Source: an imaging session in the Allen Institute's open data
# When a mouse stops working, most inhibitory cells in its visual cortex quieten and a few switch on

About 22 minutes into a training session, this mouse stopped licking and sat still. Two minutes later a free drop of water brought it back. Then it stopped again, and by the end of the hour it had taken 15 long rests. The screen kept showing the same four patterns throughout, so the inhibitory neurons of its visual cortex could be watched crossing the same boundary again and again.

They crossed it in two steps. Most of them quietened within seconds of the last movement. Only after about 12 seconds did a minority near the cortical surface become more active, accompanied by a 4 Hz rhythm. A third, small group signalled changes on the screen almost as strongly as before. The population also kept an almost error-free record of which pattern was showing, while the mouse did nothing about it.

## The cells and the task

Inhibitory neurons release GABA and control when, and on which part of the cell, their excitatory neighbours can be driven. Other work divides them into families. Parvalbumin cells mainly inhibit cell bodies, somatostatin cells inhibit dendrites, and VIP cells inhibit other inhibitory cells. Neurogliaform cells, common in the outermost layer, spread a slow and diffuse inhibition.

In this five-month-old female, the calcium indicator jGCaMP8s was targeted to all inhibitory families at once. Two-photon imaging followed 695 cell bodies in a 400 µm wide column of primary visual cortex, at eight depths from 30 to 298 µm, spanning roughly layers 1 to 3. Another 143, mostly too noisy or at the edge of the image, were left out. Activity is given as ΔF/F, the percentage by which a cell's fluorescence exceeds its baseline. No cell's family is known. The group names below describe what the cells did, and any molecular identity is a guess.

The mouse, kept on a water ration, was at an early stage of learning to report visual changes. A stationary striped pattern, or grating, stayed on the screen and turned by a right angle 296 times, typically about ten seconds apart. A lick within a second earned water, and licking too early postponed the change. The first five changes came with a free drop, as did any change that followed ten misses in a row.

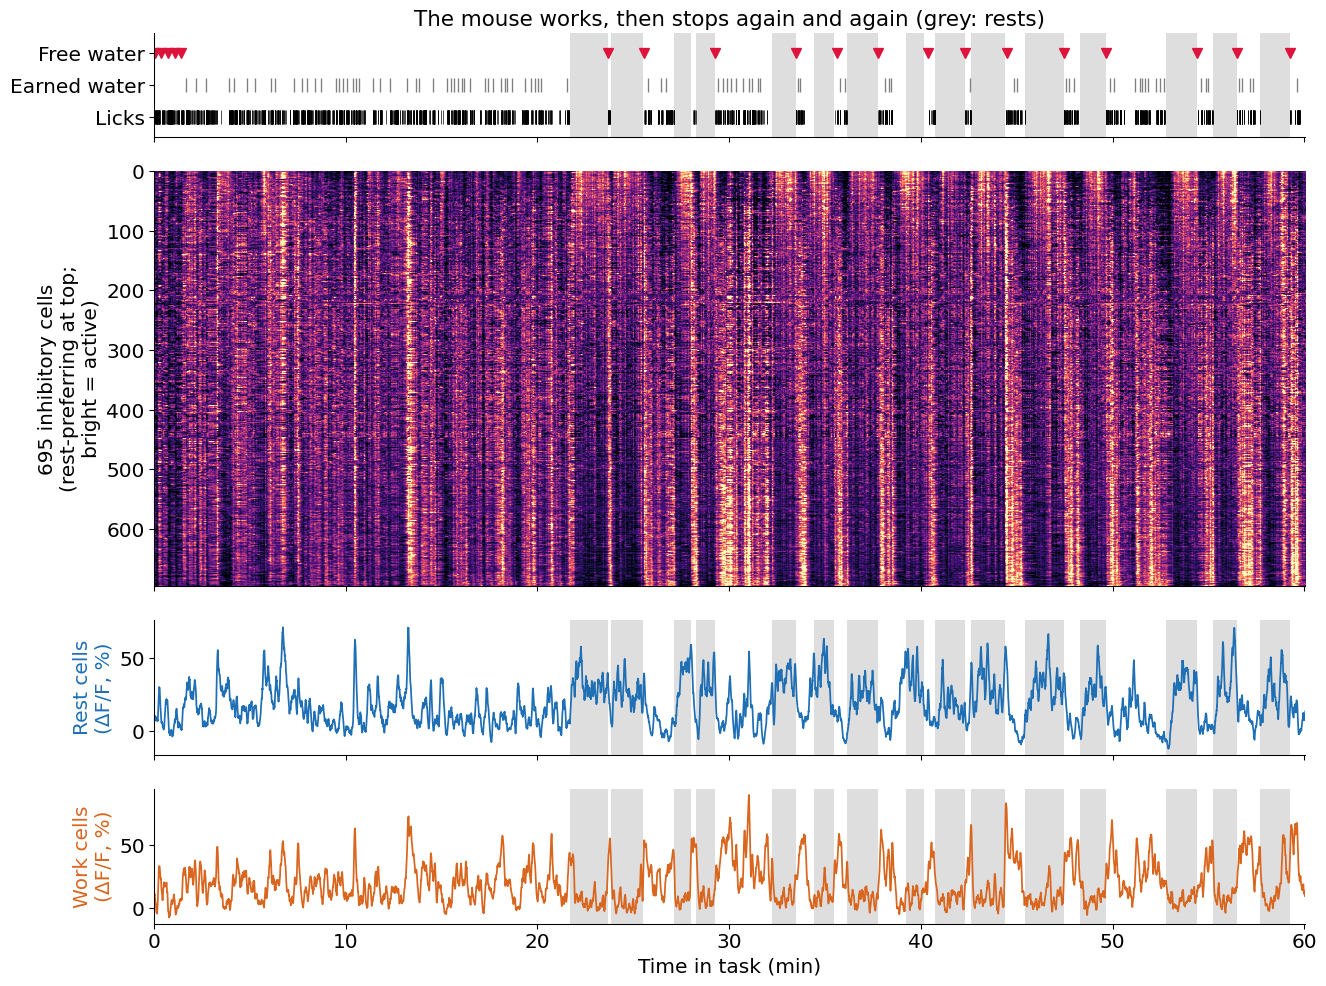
While working, the mouse caught 62% of 146 changes, with a median delay of 0.55 s. It licked on 24% of comparable occasions without a change, so it was using the screen. It hardly ran, but gave the wheel brief, mostly backward shoves.

The 15 rests, with no licking or appreciable wheel movement, lasted 53 to 121 s and filled 21 minutes. Ten ended with a free drop. The mouse licked within 0.8 s of all 14 drops that followed a run of misses, and after 11 of them it caught the next change. It was therefore easy to rouse and still willing to drink. Without pupil or brain-wave measurements, quiet waking cannot be separated from drowsiness.

## 1. Most inhibitory cells quieten at rest, but one in eight does the opposite

Two-thirds of the cells, 465 of 695, were reliably less active during rests than during the work on either side. Of these, 52 belong to a visually driven group described below. The other 413, the "work cells", fell on average from 29% to 6% ΔF/F. The short bouts of work between rests were especially lively, however. In the steady work of the first 22 minutes these cells averaged only 18%, and against that level about half of all cells reliably quietened at rest.

Another 81 cells, 12% of the population, went the other way. These "rest cells" rose from 12% to 34%, and as a group they rose in all 15 rests. Work cells and rest cells are the two ends of a continuum, but each cell's leaning was a stable trait: across the population, its size in the first seven rests predicted its size in the last eight with a correlation of 0.96.

Cells count as rest cells only if they brightened even before any correction for background light. The surrounding mesh of axons and dendrites, the neuropil, dimmed slightly. Rest cells sat among work cells at the same depths and switched on long after movement had ceased. Background contamination and tissue movement are therefore poor explanations.

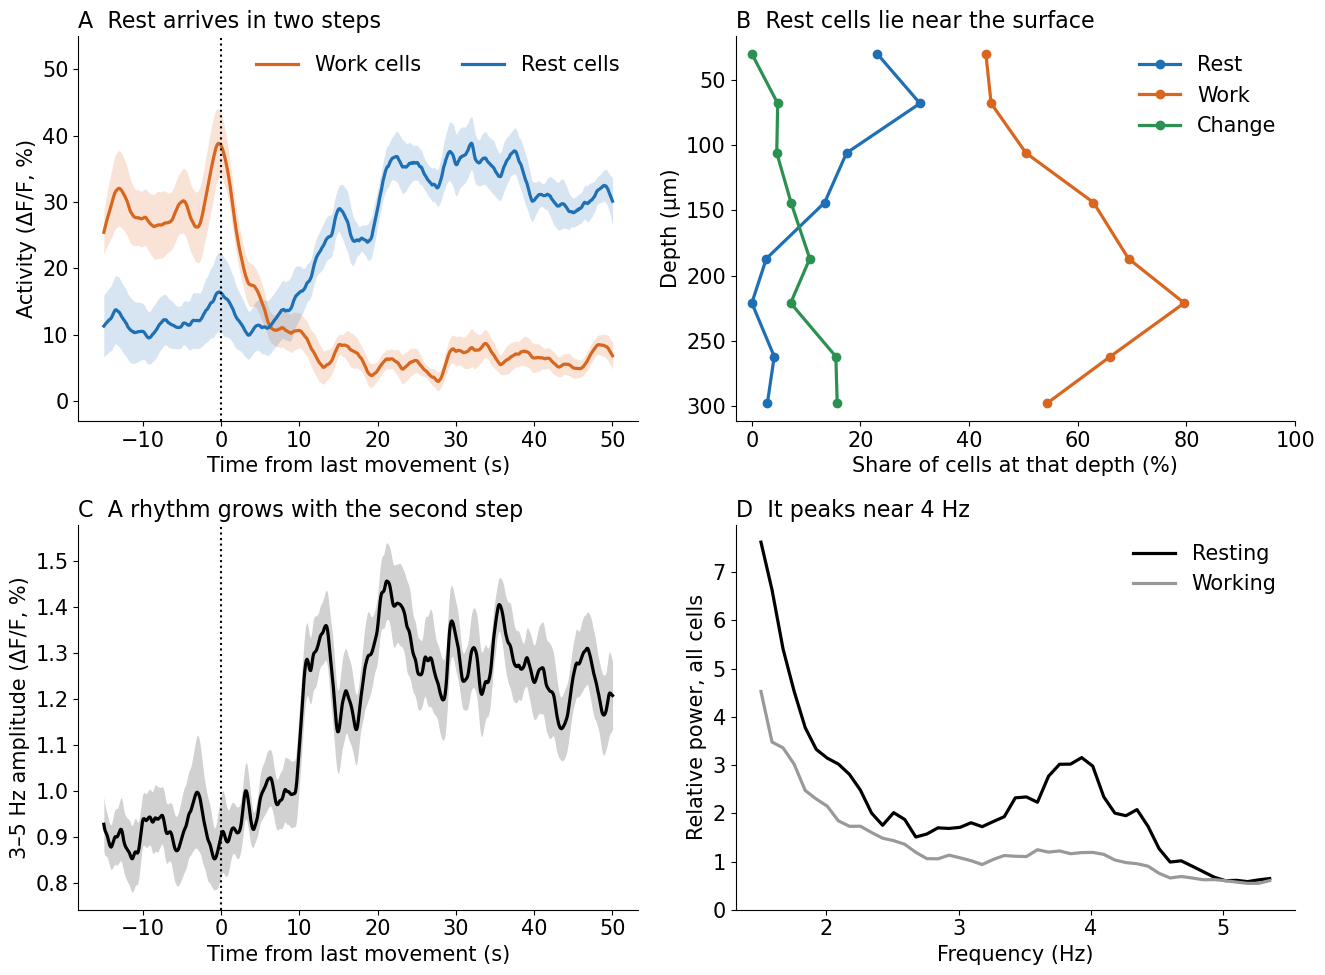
Rest cells were concentrated near the surface (panel B; shading in the time courses is the standard error). They made up 21% of cells above 150 µm, peaking at 31% at 68 µm, but only 2% of those below. Including 37 weaker candidates softens this contrast to 25% against 9%. Work cells were most dominant at 221 µm, where they were 80% of the population.

Rest cells did not make up for the others. The population's average activity roughly halved at rest and fell at every depth, though least near the surface. Rest thus lowers inhibitory activity overall and tilts what remains towards layer 1 and the top of layer 2.

Opposite responses to arousal are known among inhibitory cells. Bugeon and colleagues (2022, Nature) found that subtypes favouring rest express more inhibitory receptors for acetylcholine, a transmitter whose level rises with arousal. These included parvalbumin basket cells, one neurogliaform subtype and a putative layer 1 VIP type. The last two would fit the shallow position seen here. Long-range somatostatin cells also favour low arousal, but they are under 1% of inhibitory neurons (Ratliff and colleagues, 2026, Nature), too few to account for this group.

## 2. Rest cells rise several seconds after work cells fall

Work cells completed half their fall about 3.6 s after the last movement (panel A). Rest cells barely changed for the first ten seconds. They reached half their rise at about 12 s, with a 95% interval of 11 to 20 s, and levelled off after about 20 s. In individual rests the halfway point ranged from 3 to 22 s. Between roughly five and ten seconds, both groups were quiet.

The delay is much longer than the indicator's response time. It also argues against a simple seesaw in which work cells directly hold rest cells down, because release should then be prompt. Nor did the two groups oppose each other from moment to moment: within either state, pairs drawn from the two groups were weakly positively correlated, at 0.12 to 0.16. A plausible guess is that work cells lose a fast, movement-linked drive first, and that rest cells emerge only as a slower arousal signal such as acetylcholine fades.

The return could be quicker. Between two and six seconds after a free drop, rest cells had already halved their activity, from 28% to 14%, and work cells had risen from 10% to 35%.

Rest cells were not pure reporters of stillness, however. In the five rests that the mouse ended by itself, they stayed active through the first seconds of movement. They also joined occasional large bursts during work. Their activity before a change weakly predicted a miss in the working mouse, but added nothing reliable once the time in the session and the time since the last lick and movement were allowed for.

## 3. A 4 Hz rhythm arrives with the rest cells

During rests, the summed activity of the population developed a small ripple peaking at 3.9 Hz (panels C and D). Power between 3 and 5 Hz exceeded that of the neighbouring work periods in all 15 rests, by a median factor of 2.4. The ripple was half developed about 10 s after the last movement, close to the rise of the rest cells. Within rests, its strength rose and fell with their activity (correlation 0.35) and ran weakly against that of the work cells (−0.22).

The rhythm was plain in the neuropil. It was faint in any one cell but nearly universal: 97% of cells were within a quarter cycle of the population. Tissue movement would tend to brighten some cells while dimming others. The timing across depths also fitted a true 4 Hz signal, and did not fit a heartbeat near 7 Hz masquerading as one. A contribution from breathing cannot be wholly excluded.

Electrical recordings show a 3 to 6 Hz rhythm in the visual cortex of awake, immobile mice. It is strongest in layer 4, where thalamic input arrives, and may correspond to the primate alpha rhythm (Senzai and colleagues, 2019, Neuron). This is probably the same rhythm. If so, the second step marks the entry of cortex and thalamus into an idling state. Whether rest cells help to bring that about or merely follow it is unknown.

## 4. A small, deeper group reports changes whether or not the mouse acts

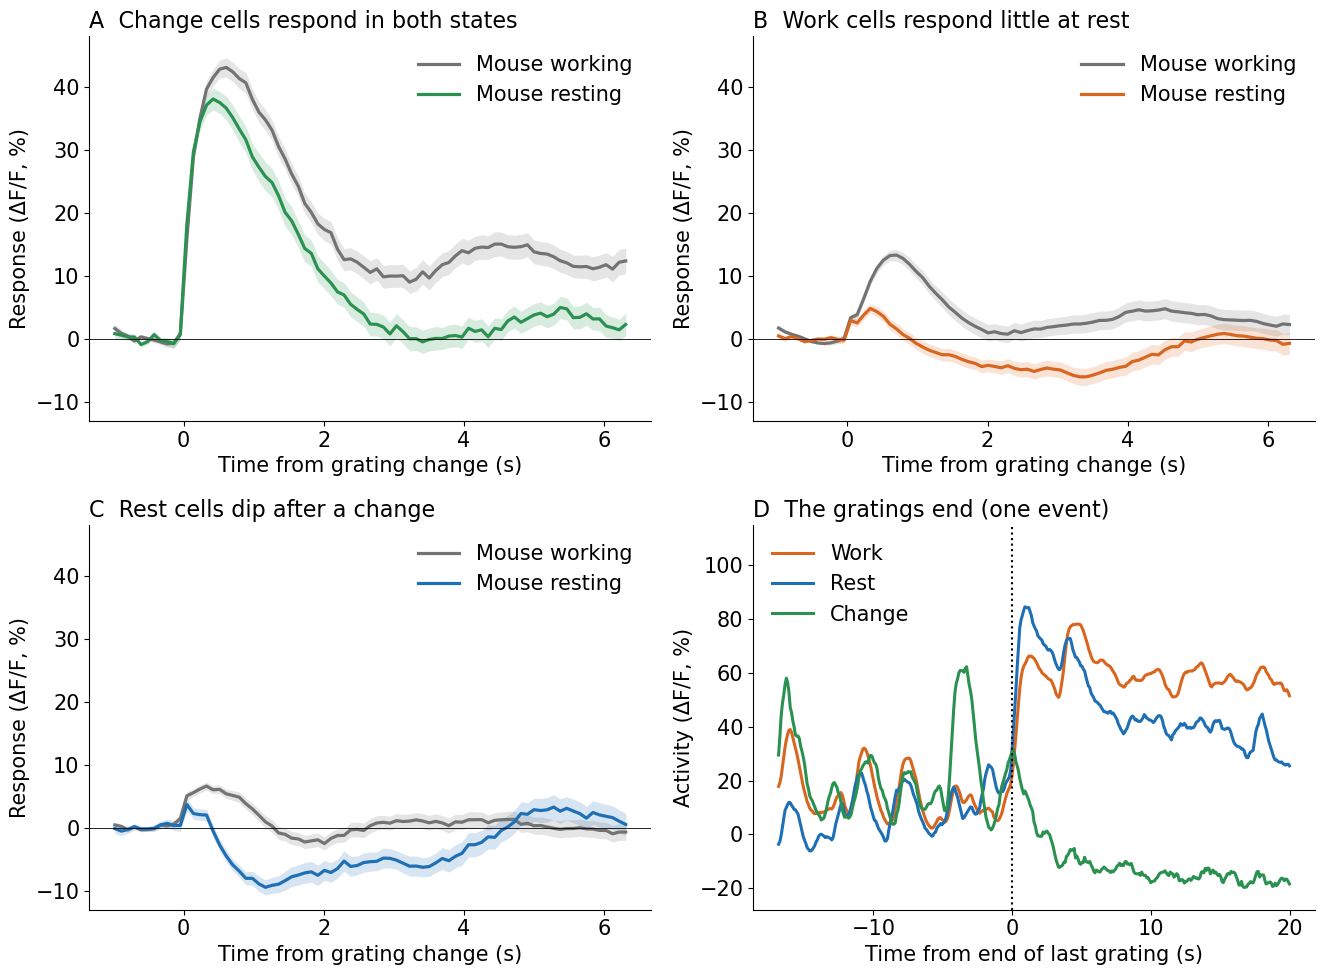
One group of 57 cells, 8% of the population, stood apart by fluctuating together in the intervals between changes. Of these, 54 fell into the same group in each half of the session taken separately. Although recognised without reference to their immediate visual responses, they included 37 of the 40 cells that responded most strongly to a change during rest. These "change cells" were absent among the 65 cells at 30 µm and made up 16% of those at the two deepest levels.

Their response peaked within about half a second and, at rest, had halved by 1.5 s (panel A). Over the first three-quarters of a second it averaged 36% ΔF/F during work and 34% during rest. In the working mouse it was 36% on both caught and missed changes. Rest lowered the background activity of these cells and made their response fade sooner, but left its first part almost intact. The mouse's failures were therefore not failures of the change to reach this part of cortex.

The response also did not wear out. It averaged 37%, 32% and 35% in successive thirds of the hour, and did not depend reliably on how long the previous grating had been showing. Change cells did not signal changes alone, however. A shove of the wheel without any change raised them by about 15%, so movement probably adds to their response during work.

Work cells looked quite different (panel B). They responded to a change by 9% during work and only 3% during rest. That might suggest a threefold boost from attention, but movement is a sufficient explanation. The mouse moved the wheel at almost every change it caught and at most of those it missed while working. Shoves without any change raised these cells by 13%, whereas the ten changes during work that drew no movement raised them by only about 2%, much as at rest.

Somatostatin cells are the best guess for the change cells. They are scarce in layer 1, pool input from nearby excitatory cells, and respond strongly to large, high-contrast gratings (Millman and colleagues, 2020, eLife).

## 5. In the resting mouse, a change that excites change cells suppresses rest cells

During rests, a new grating lowered activity in 59 of the 81 rest cells (panel C). The group fell by 9 percentage points at 1.2 s, nearly a third of its standing level, and recovered only after about 4.6 s. Work cells showed a shallower, later dip. Trials with a larger change-cell response had a deeper dip in rest cells (correlation −0.33 across 118 changes). The effect depended on the pattern, and for one of the four gratings the dip was only fleeting.

This opposition stood out against a generally cooperative population. Between changes, the average pair of cells correlated at 0.25, and a single shared fluctuation accounted for 30% of the variance. Coupling hardly weakened with distance, from 0.31 for neighbours at one depth to 0.28 for cells over 300 µm apart. Pairs within each of the three groups correlated at about 0.4. Pairs of one change cell and one rest cell averaged −0.14. Both negative correlations need caution, since they vanish without the correction for background light. The dip itself is clear either way.

The sharpest contrast came when the gratings ended and the screen presumably went blank (panel D). The mouse stayed still, yet work cells climbed from 15% to 59% and rest cells from 8% to 40%, measured 5 to 20 s afterwards. Change cells fell to their lowest sustained level of the hour. So work cells do not need movement to be active, and the standing grating may have been holding much of the population down. This was a single event that could also have aroused the mouse, and the 20 s before the first grating showed no such extreme pattern.

Somatostatin cells are known to inhibit other inhibitory families, and high-contrast gratings suppress many VIP cells (Millman and colleagues, 2020). The simplest reading is that visual contrast drives change cells, which then restrain the others. A shared input with opposite effects on the groups would fit these observations too.

## 6. The population holds the identity of a motionless pattern without fading

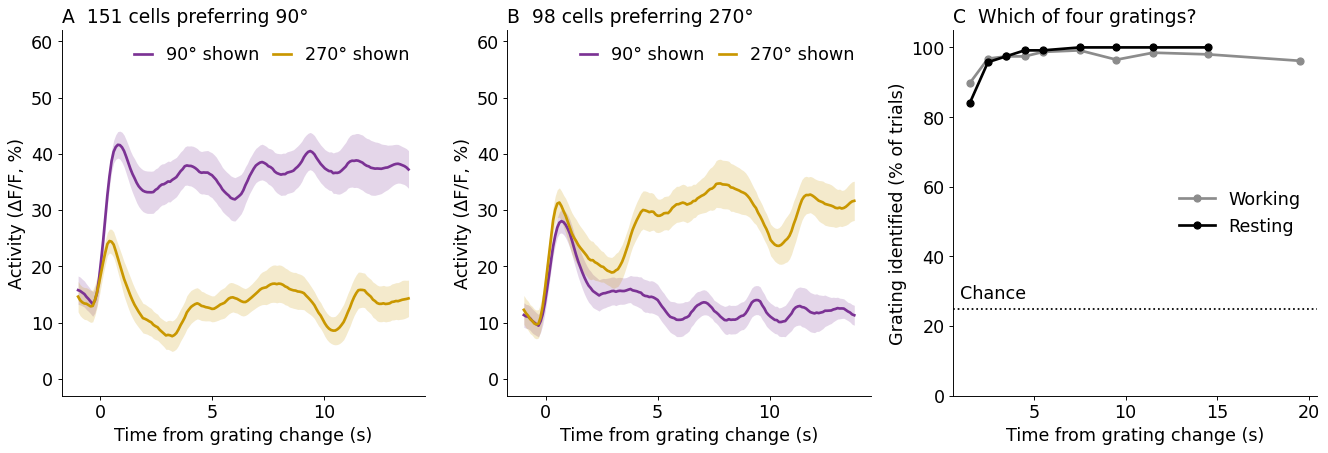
The burst at each change was brief, but information about the grating outlasted it. Between 4 and 6.5 s after a change, 76% of cells still distinguished the four gratings, including 63% of rest cells. The population's activity identified the grating on 99% of held-out trials, against 25% by chance. Fifty randomly chosen cells sufficed for 92%, and fifty from the shallowest level gave 81%.

The same pattern of activity still identified 68 of 70 gratings after 14 s, and 28 of 29 after 19 s (panel C). The gap between a selective cell's best and worst grating was about 14 percentage points at 1 to 3 s and 20 points at 13 to 15 s. The selective part of the response thus built up and stayed while the initial burst died away.

The four gratings, labelled 0°, 90°, 180° and 270°, contain only two orientations. Gratings half a turn apart should differ only in where their light and dark bars fall. Yet 60% of cells told apart the members of at least one such pair, where shuffled trials typically yielded none. Panels A and B show two opposing sets of cells, chosen on short presentations and displayed on separate, long ones. The orientations were also unequal: 83% of selective cells were most active for the 90° or 270° grating.

Inhibitory cells are often described as broadly tuned, because they pool many excitatory neighbours. Pooling need not erase bar position, though, if those neighbours all view the same patch of screen and that patch lies under a light bar in one grating and a dark bar in the other. In keeping with this, the neuropil carried a smooth map of preference and also identified the grating well. Cells within 50 µm shared their preference between 90° and 270° in 65% of pairs, against 51% for distant cells. Opposite preferences were still intermingled, so the cells did not simply mirror their background. Small eye movements, which were not measured, may be what keeps the signal from fading.

## 7. These preferences survive both the hour and the change of state

Among 440 cells that were selective in the first half of the session, 68% had the same best grating in the second half, against 37% expected by chance. The typical cell's profile across the four gratings correlated at 0.89 between halves. The population patterns of the first 20 minutes identified 94% of gratings in the last 20.

More strikingly, patterns taken only from the opening stretch of work identified 94% of the gratings shown during rests, even though most cells had by then shifted their overall activity. State did affect the strength of the signal: in work cells, the differences between gratings shrank by about 30% at rest. But the typical selective cell's profile still correlated at 0.8 between work and rest. State seems mainly to set how active each cell is, while stable visual connections probably set which pattern it favours.

## What this suggests

In this one mouse, disengagement lowered and redistributed the activity of inhibitory cells while largely sparing their visual signals. Most of them went quiet, and after a pause a superficial minority became active as a slow rhythm set in. Layer 1 is where feedback from other brain regions meets the dendrites of excitatory cells. One guess is that rest cells damp that feedback while leaving the incoming picture alone, although Bugeon and colleagues found that subtypes favouring rest tend to send less of their axon into layer 1. Testing it would require knowing their molecular identity and recording the excitatory cells they are presumed to inhibit.

